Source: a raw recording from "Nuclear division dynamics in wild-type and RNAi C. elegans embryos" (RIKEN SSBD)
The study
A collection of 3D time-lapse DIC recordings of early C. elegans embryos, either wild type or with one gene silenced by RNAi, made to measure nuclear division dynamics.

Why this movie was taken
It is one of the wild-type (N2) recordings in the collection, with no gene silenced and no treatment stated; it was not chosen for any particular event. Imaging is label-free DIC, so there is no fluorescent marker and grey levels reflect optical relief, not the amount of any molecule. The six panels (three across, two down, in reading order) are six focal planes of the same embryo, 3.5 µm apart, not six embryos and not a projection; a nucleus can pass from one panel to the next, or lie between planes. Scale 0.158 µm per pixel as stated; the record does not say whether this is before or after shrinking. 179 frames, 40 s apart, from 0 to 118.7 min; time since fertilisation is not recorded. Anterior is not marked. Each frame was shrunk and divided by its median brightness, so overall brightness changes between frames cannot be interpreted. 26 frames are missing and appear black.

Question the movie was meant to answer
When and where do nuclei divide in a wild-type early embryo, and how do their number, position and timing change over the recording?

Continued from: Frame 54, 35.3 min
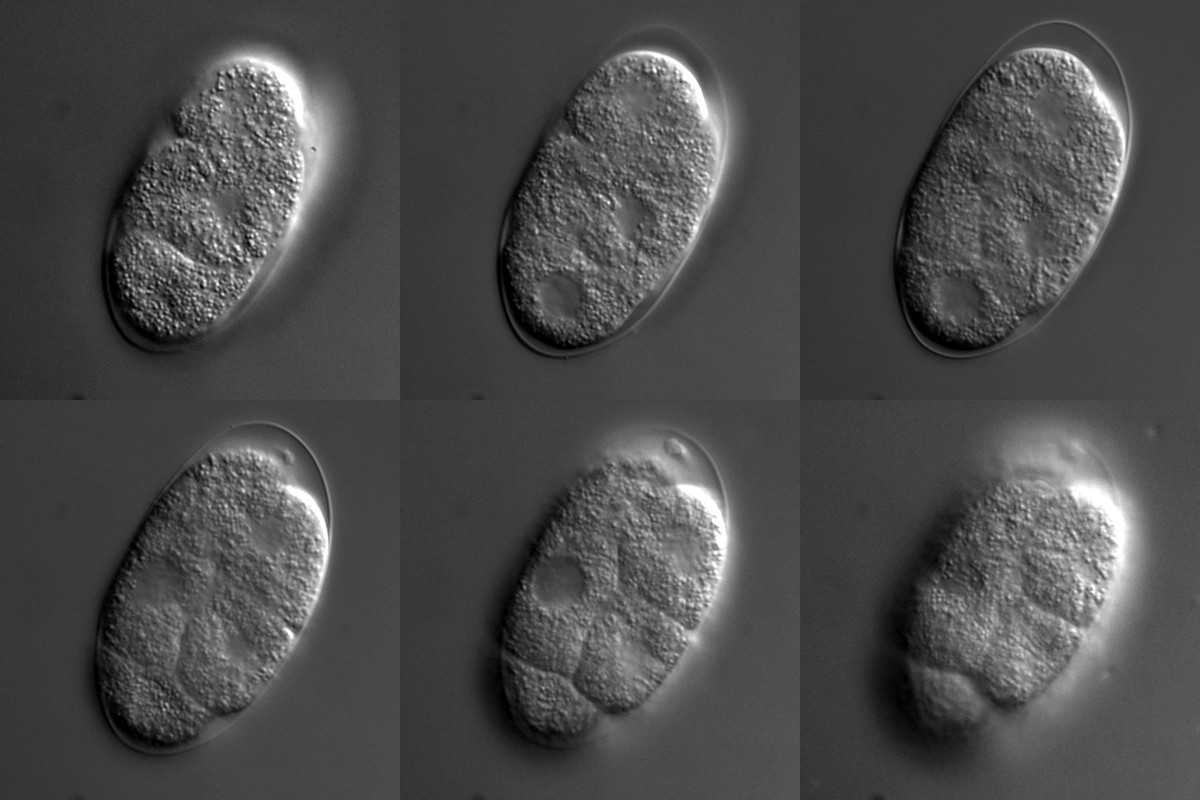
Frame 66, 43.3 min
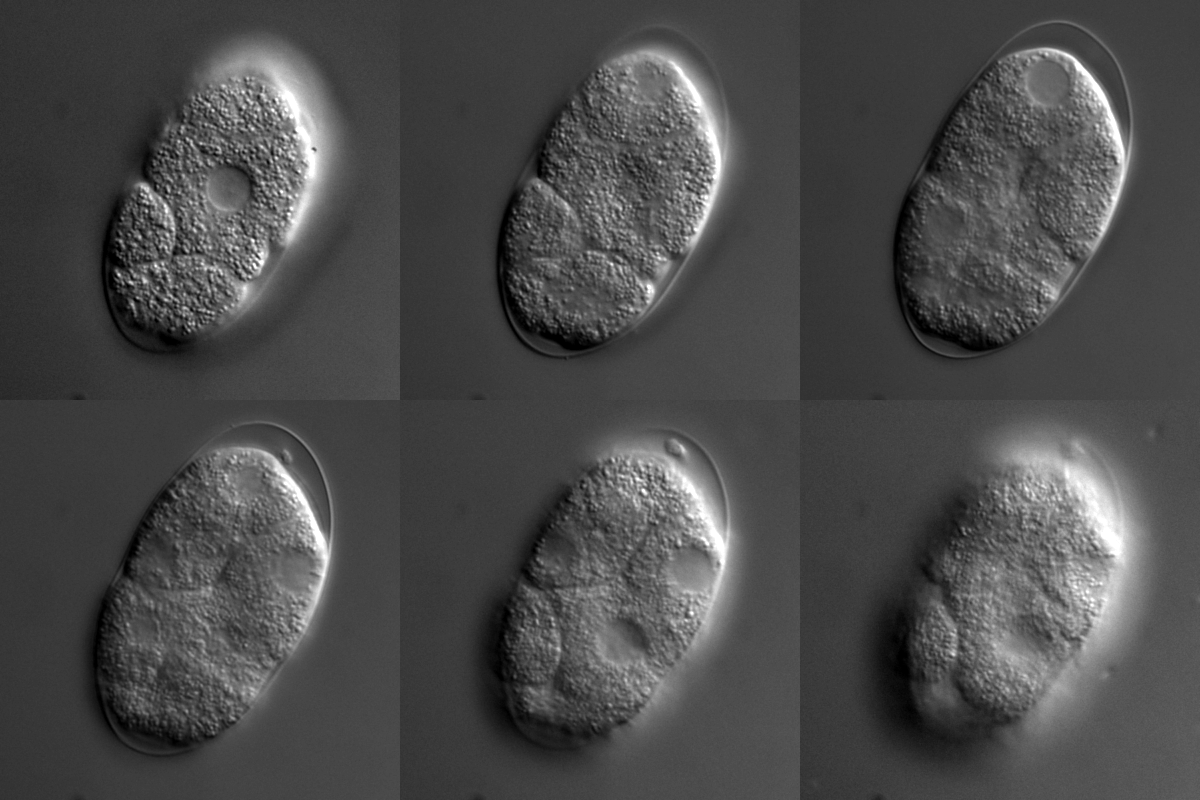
ABa and ABp finish dividing, EMS follows, and P2 enters mitosis last, leaving seven cells. At 36.7–38.0 min ABa's anterior notch deepens and a border separates ABal from ABar, so the earlier "step" was probably its furrow. The four AB daughters then rebuild round nuclei, which enlarge by 43.3 min. ABal and ABpl lie shallower and farther forward than ABar and ABpr, supporting the chiral skew and the upper side as left.

EMS's nucleus is visible at 38.0 min but lost by 39.3 min. EMS then cleaves across the embryo's long axis, and by 42.0 min a membrane separates anterior MS from E, which borders P2. From other work, P2's Wnt and Src signals align this spindle and specify E as endoderm, partly by lowering nuclear POP-1.

P2's nucleus remains recognisable at 42.0 min, then becomes an elongated, poorly bounded clearing, probably envelope breakdown and a forming spindle. No P2 furrow is visible.

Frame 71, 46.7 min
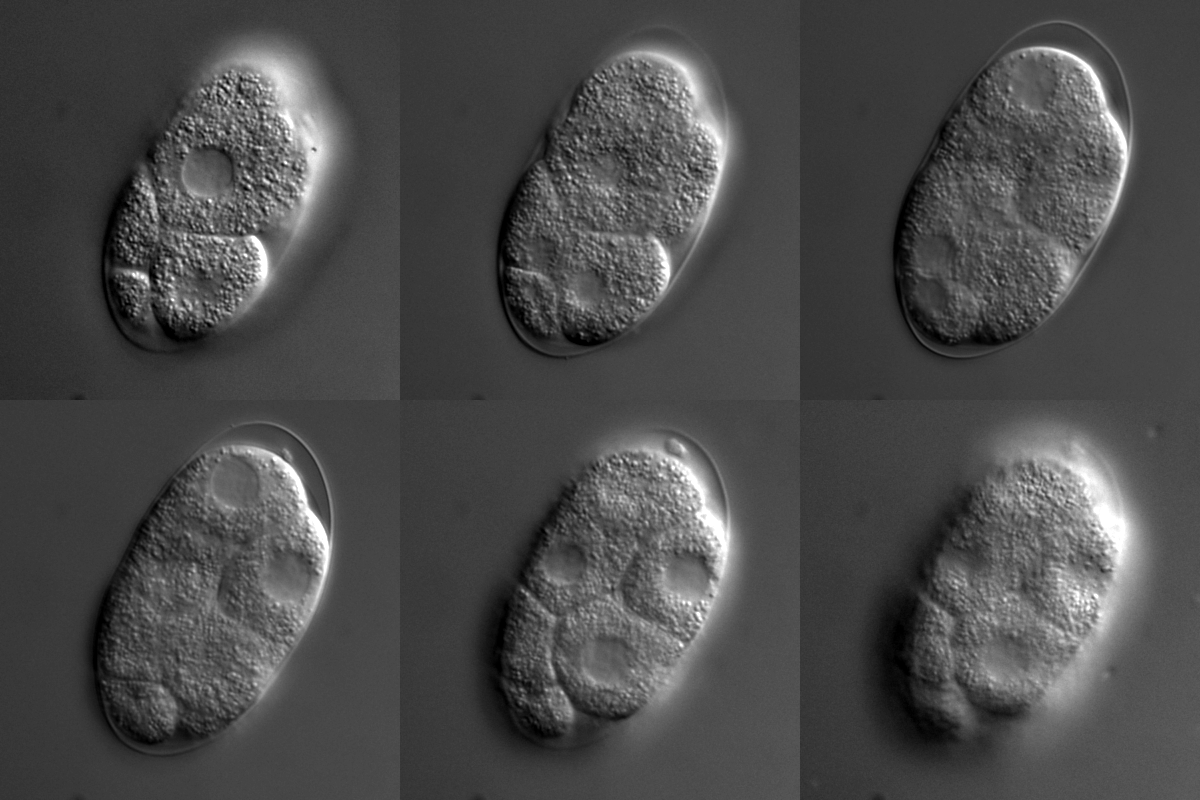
P2 completes its asymmetric division, bringing the embryo to eight cells and ending the third round of cleavage. Its posterior surface indents by 44.0 min, the furrow cuts deeply by 44.7, and borders outline both daughters by 45.3, about 2–3 min after EMS's furrow, so the AB–EMS–P2 order holds. The larger daughter, dorsal and shallower, is C; the smaller, ventral one beside E is P3. In other work, contact with EMS, through MES-1/SRC-1, orients P2's polarity so that P granules and PIE-1 enter P3, next to the gut lineage. These molecules are invisible here.

E, MS, C and P3 have recognisable nuclei by 46.7 min, with C's and P3's still small, as expected soon after mitosis. The four AB nuclei remain round and large, so none has visibly entered its next mitosis.

ABal's nucleus sinks about one plane as a dorsal cleft appears near the ABal–ABar boundary from 44.7 min. Both cells were already separate, so this is probably cell rounding or rearrangement, not a furrow.

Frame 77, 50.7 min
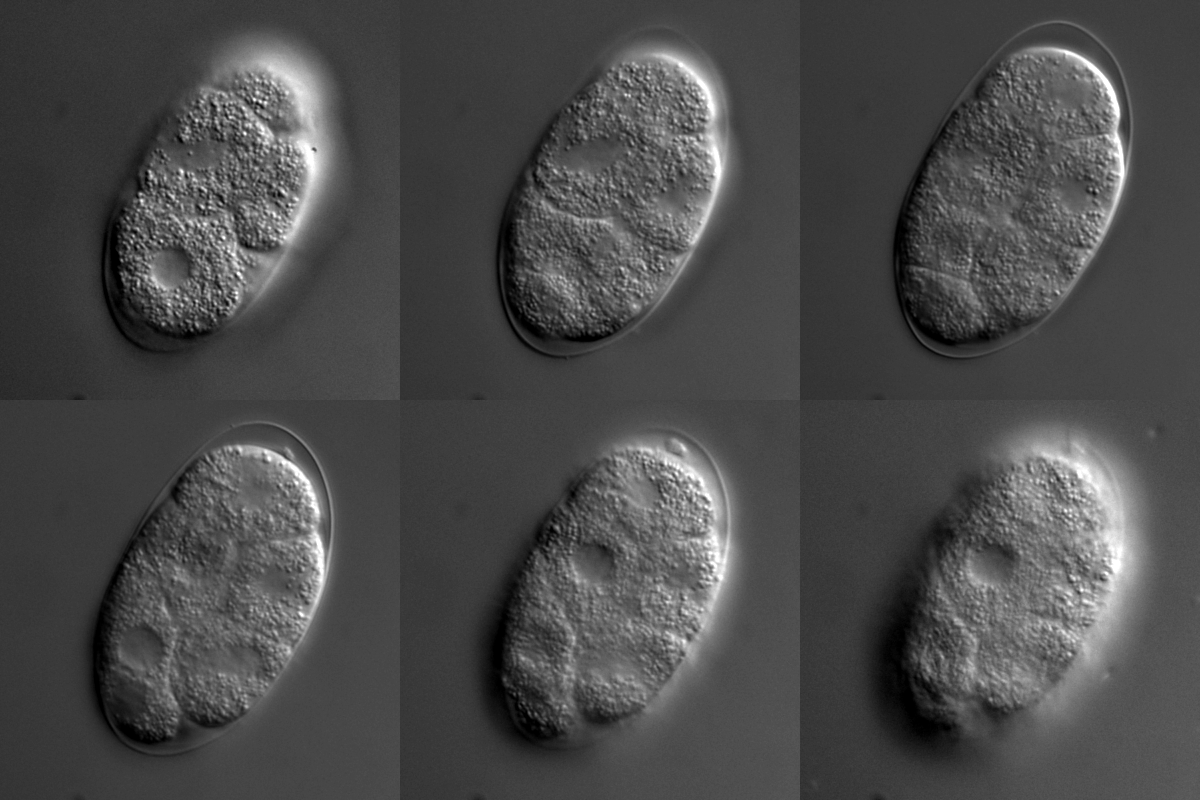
The four AB granddaughters enter mitosis almost together, opening the next AB round while the embryo remains at eight cells. Their nuclei are still recognisable at 48.0 min, lose definition from about 48.7 and become irregular or elongated granule-poor areas by 50.0–50.7, as expected when envelopes break down and spindles form. The AB cycle is therefore roughly 15–16 min, allowing for the missing frames at its previous mitotic entry. No new furrow is clear. MS, E and C keep round nuclei, so the AB lead persists; in other work, descendants of AB stay synchronous through inherited cell-cycle regulators.

The embryo also appears to roll about its long axis. C shifts ventrally across the upper planes, E and MS sink, and ABar's clearing rises, a coherent turn that brings the dorsal side toward the viewer. Cell shape changes within the shell probably drive it. A lobe emerging beside C from 50.0 min may be ABpr carried upward, or ABpl elongating; the planes do not settle this.

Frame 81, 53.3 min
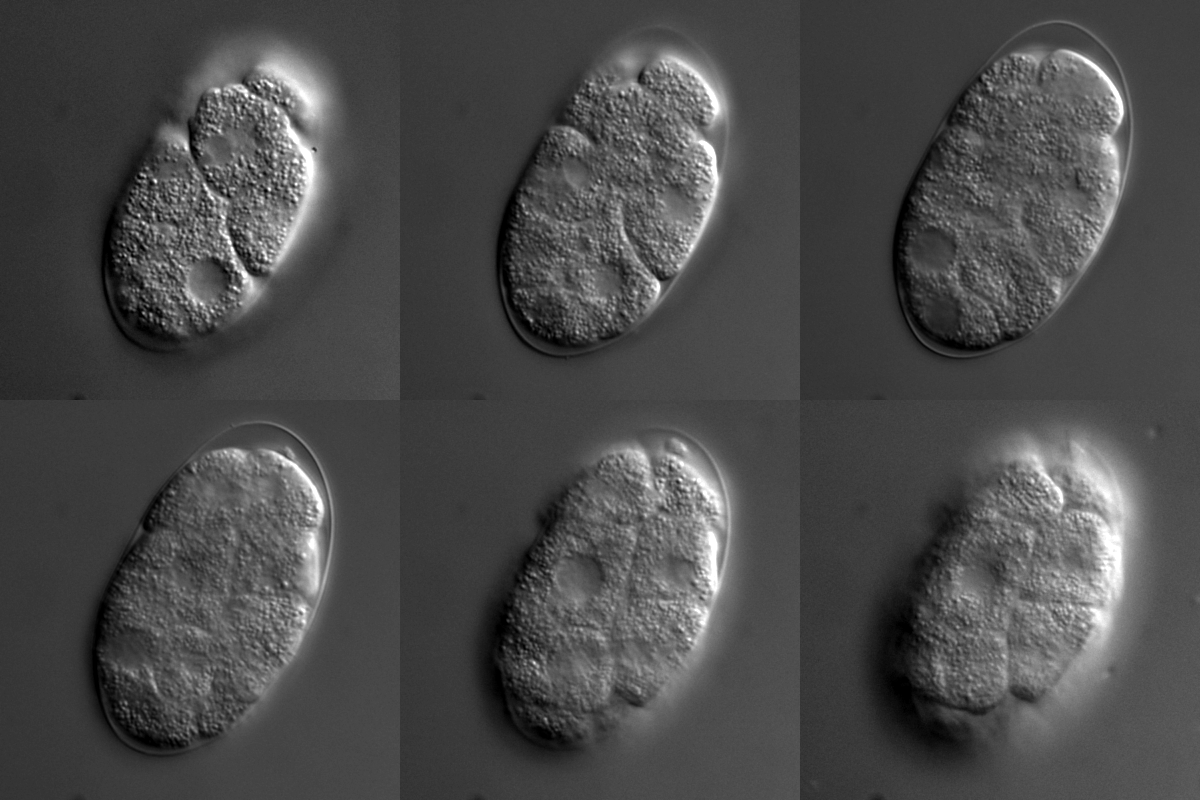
The four AB granddaughters go through anaphase and cytokinesis nearly together, probably taking the embryo to twelve cells, although not every daughter can be followed. Clefts deepen by 52.0 min at the anterior and between dorsal cells in the deep planes. In the uppermost cell, probably ABpl, the clearing lies across the embryo; by 53.3 min a cleft separates ventral and dorsal cells there, and small clear areas suggest their nuclei are reforming. The lobe beside C looks continuous with this cell at 52.0 min, favouring ABpl elongation over ABpr being carried upward.

C, MS and the E/P3 pair keep round nuclei, so their delay persists. C's nucleus shifts back dorsally, mainly by 52.0 min, and the E-region nucleus rises about one plane: the earlier roll partly reverses, probably as elongating AB cells push within the shell.

In other work, MS now signals through Notch to ABalp and ABara, inducing anterior pharynx fate; those contacts cannot be resolved here.

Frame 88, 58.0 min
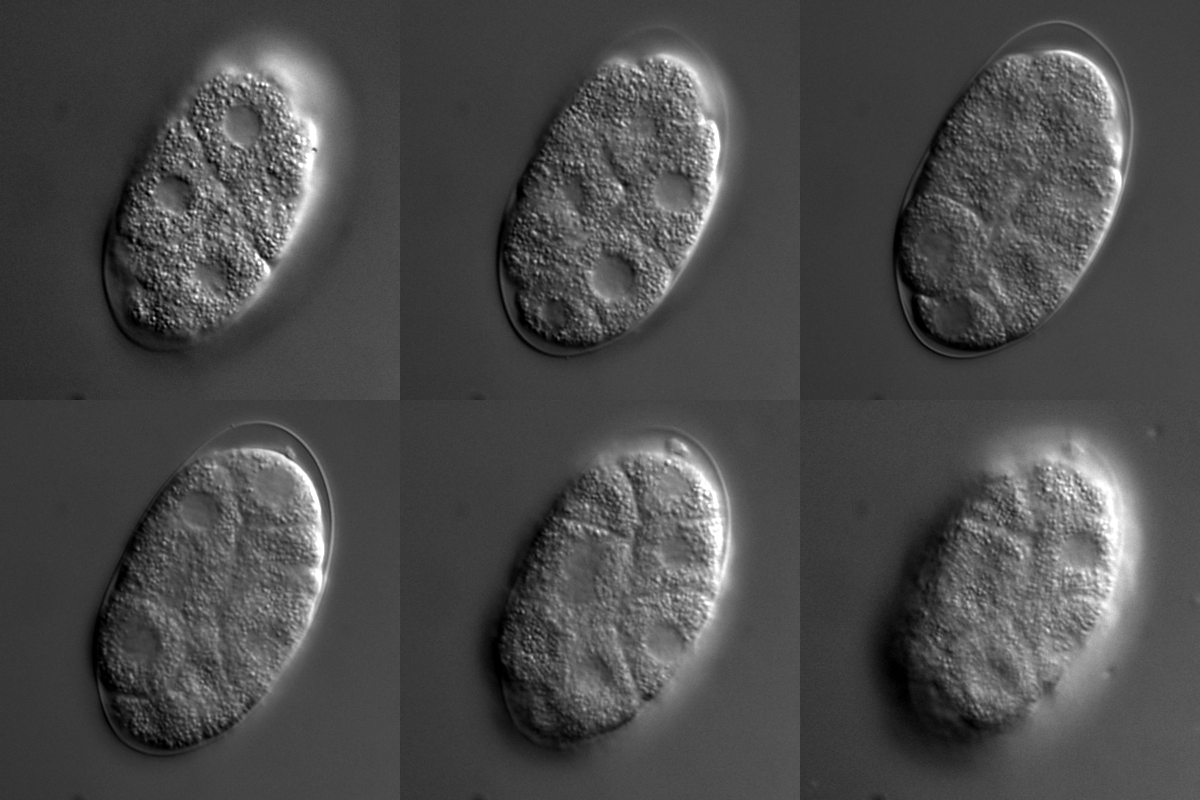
The embryo completes the AB round and begins the next step in its lineage order: MS is now entering mitosis while the new AB cells are in interphase. MS's deep nucleus stays outlined to about 56.7 min, then becomes an elongated, poorly bounded clearing by 58.0 min, probably envelope breakdown. This puts MS about 8 min behind the AB cells and gives it a cycle of roughly 19 min since EMS's breakdown. No MS furrow is visible.

AB daughter nuclei round up and enlarge across the planes. About eight can now be distinguished besides those assigned to MS, E, C and P3, strengthening the twelve-cell count. Their clefts close into broad contacts, mostly by 56.0 min, smoothing the embryo's surface as post-mitotic cortices probably relax and cadherin adhesion spreads.

E and P3 become more clearly outlined ventrally and posteriorly. E's nucleus looks fainter but remains recognisable, so it may be nearing mitosis, as expected soon after MS. C's nucleus sinks about one plane but stays round, so C still lags.

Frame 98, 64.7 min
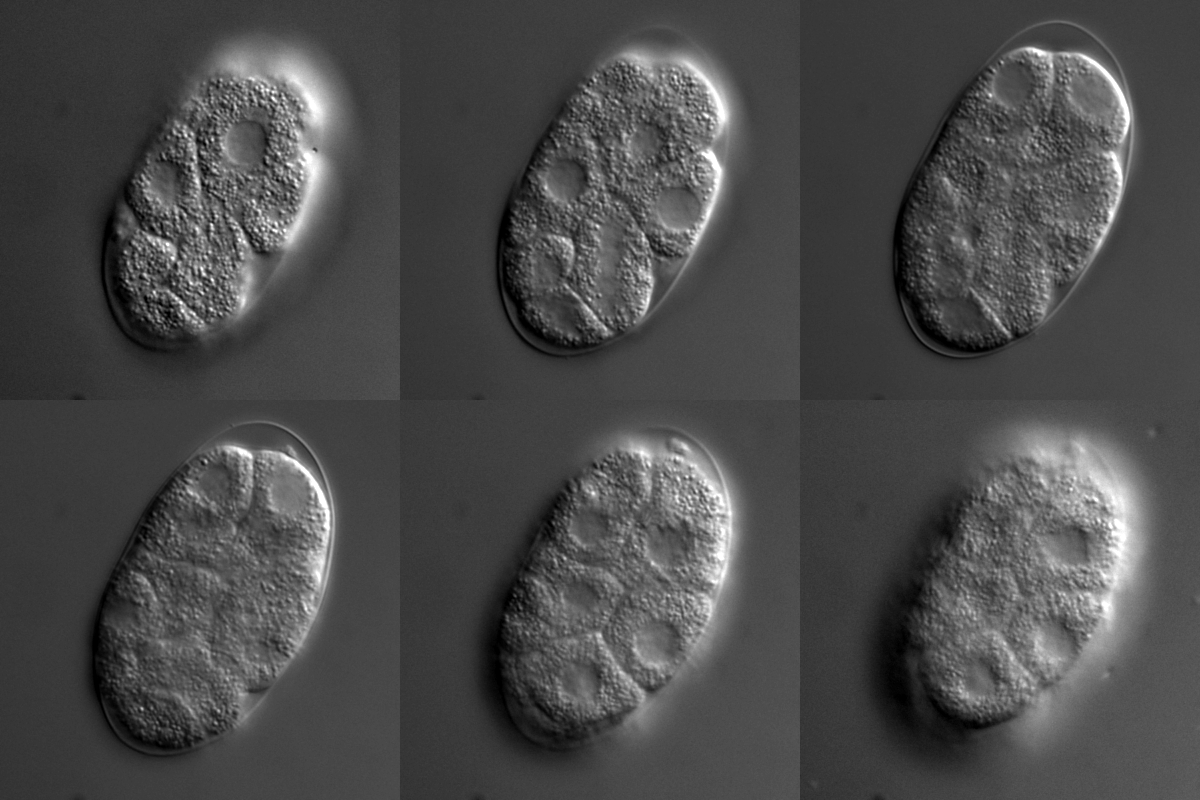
MS and E go through mitosis in quick succession and C follows, bringing the embryo to probably fourteen cells with C's division under way. MS splits along the anterior–posterior axis: its anterior half bulges by 59.4 min, a transverse border crosses the deep planes by 60.0, and nuclei, probably MSa's and MSp's, are clear in the fifth plane by 64.7. E's nucleus is lost by about 60 min, only a minute or two after MS's. Its furrow is hard to pick out on the crowded ventral side, but by 63–65 two nuclei round up in E's territory, one behind the other, as expected for Ea and Ep.

C keeps a round nucleus until about 62.7 min, which then blurs. By 64.7 C and its granule-poor area are elongated along the embryo's length, probably around a spindle; no furrow is clear. C trails MS by about 6 min, while P3's clearing remains recognisable.

The AB nuclei stay round and large. A deepening anterior cleft separates two already nucleated cells, so it is not a furrow; cell rounding or pressure from the dividing neighbours could open it. In other work, Ea and Ep cycle for about 40–42 min against 22–24 min for MSa and MSp, because E expresses the Cdk inhibitor kinase WEE-1.1, and they later initiate gastrulation (PMC4152275).

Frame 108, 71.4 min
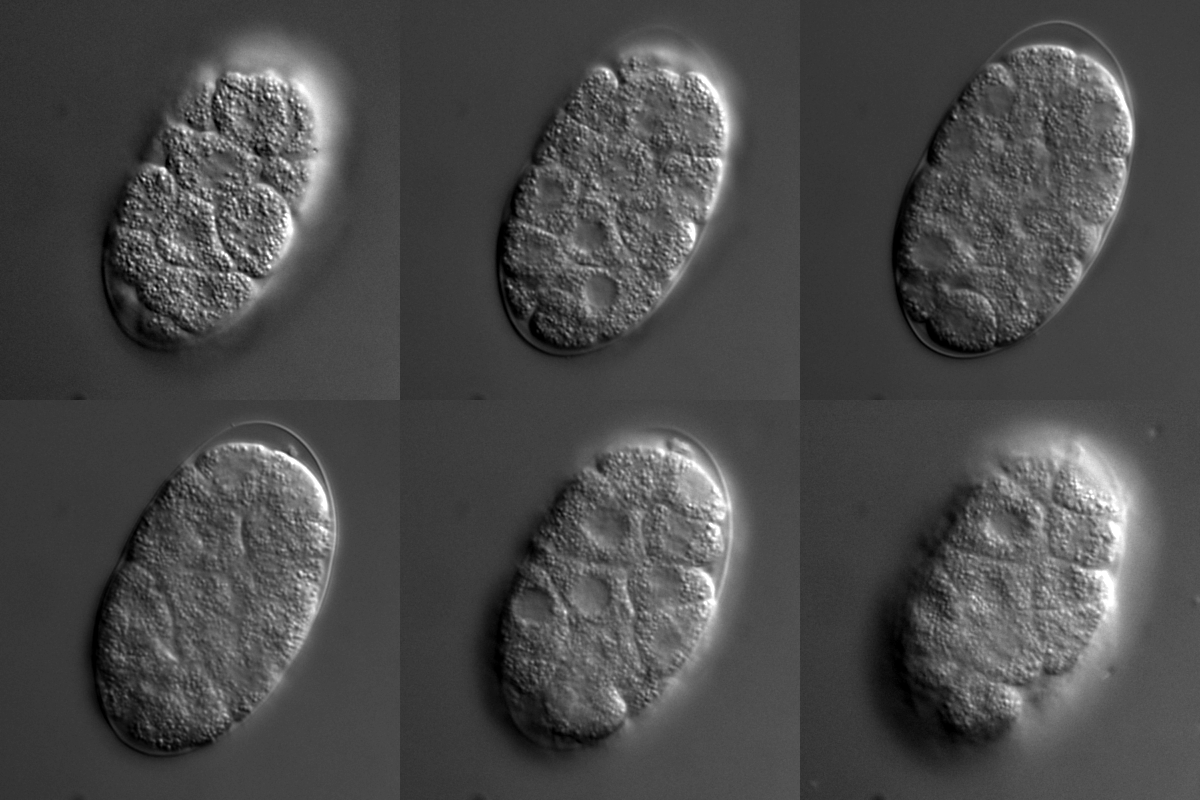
The embryo completes C's division and then sends its eight AB cells through mitosis nearly together. C's furrow crosses the embryo's length by 66.0 min, and by 71.4 two round nuclei, probably Ca's and Cp's, lie one behind the other in the second plane.

The AB nuclei remain outlined to about 66.7 min, blur around 68.0 and are mostly lost by 69.4–70.0. At 71.4 new clefts and borders cut the anterior and lateral cells, so cytokinesis is under way, heading for sixteen AB cells. This AB cycle lasts about 19–20 min, longer than the last. The anterior cleft shallows as the neighbouring nuclei disappear, which argues against rounding at mitotic entry as its cause.

P3's nucleus disappears by 69.4 min, and a curved border then outlines a small posterior cell, probably P3 splitting into D and P4. If so, about 24 cells are forming. Several deep or ventral cells, including probably MSa, MSp, Ea and Ep, keep round nuclei, so the lineages remain out of step.

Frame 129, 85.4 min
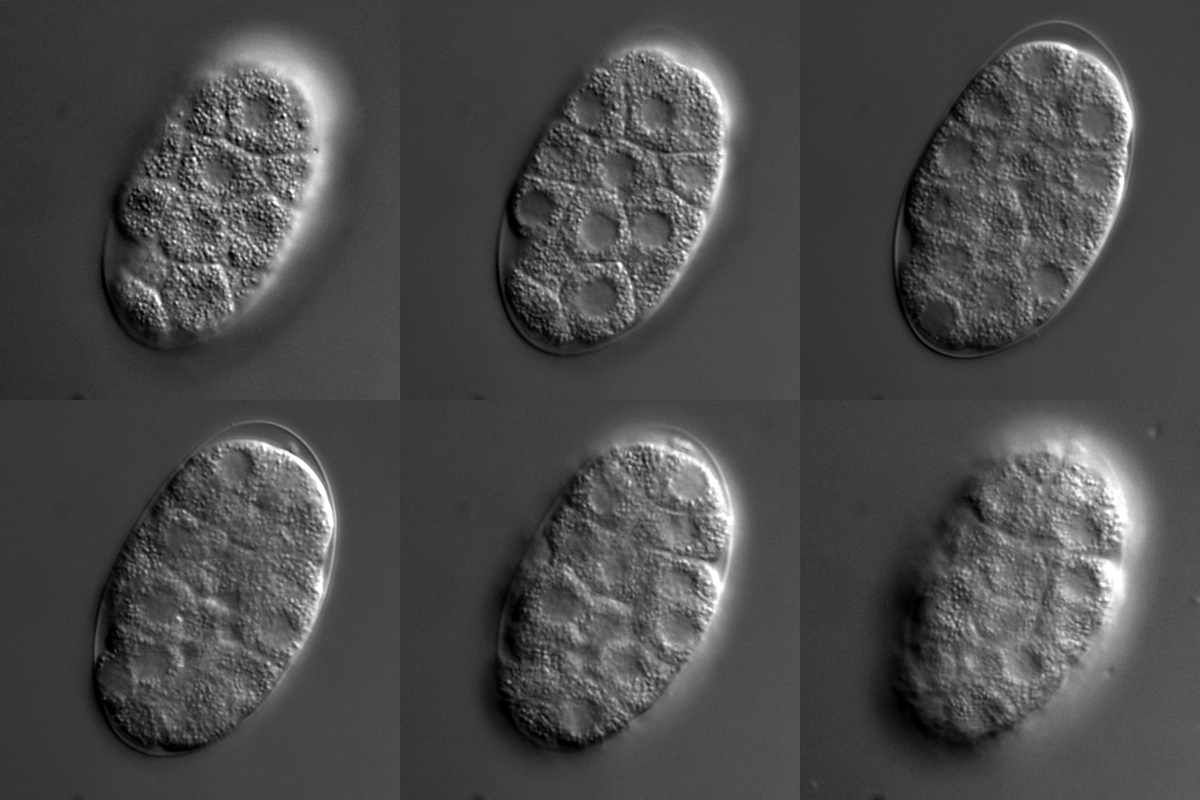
The embryo finishes the AB division, probably sends MSa and MSp through mitosis, taking it to about 26 cells, and starts moving its endoderm precursors inward. Small AB daughter nuclei appear by 73.4–76.0 min, then round up and enlarge, while the anterior and lateral clefts flatten into broad contacts. These nuclei remain outlined at 85.4 min, about 16 min after the previous breakdown, with no new AB entry visible.

Deep in the embryo, the probable MSa and MSp nuclei lose their clear outlines by 80.7 min, leaving broad, granule-poor areas. New clefts cut this region by 82.7 min and partly relax by 85.4, as expected after cytokinesis. MS descendants thus trail AB by about 10 min, after a cycle of roughly 21 min, though crowding makes individual identities tentative.

The small posterior cell contains a reformed nucleus by 76.0 min, supporting P3's division. Probable Ca and Cp nuclei remain round.

The nuclei traced back to Ea and Ep also stay round, but shift away from the ventral surface: Ea's from about 5 µm at 72 min to roughly 10–12 µm by 83–85, rising about one plane towards the embryo's middle, and Ep's from about 7 to 10 µm. A neighbouring ventral AB nucleus stays 5–7 µm deep. This fits the onset of gastrulation, which other work places at the 26-cell stage (PMC3583717), although nuclei could also sink inside cells that still reach the surface. Apical myosin constriction is the known driver and is invisible here.

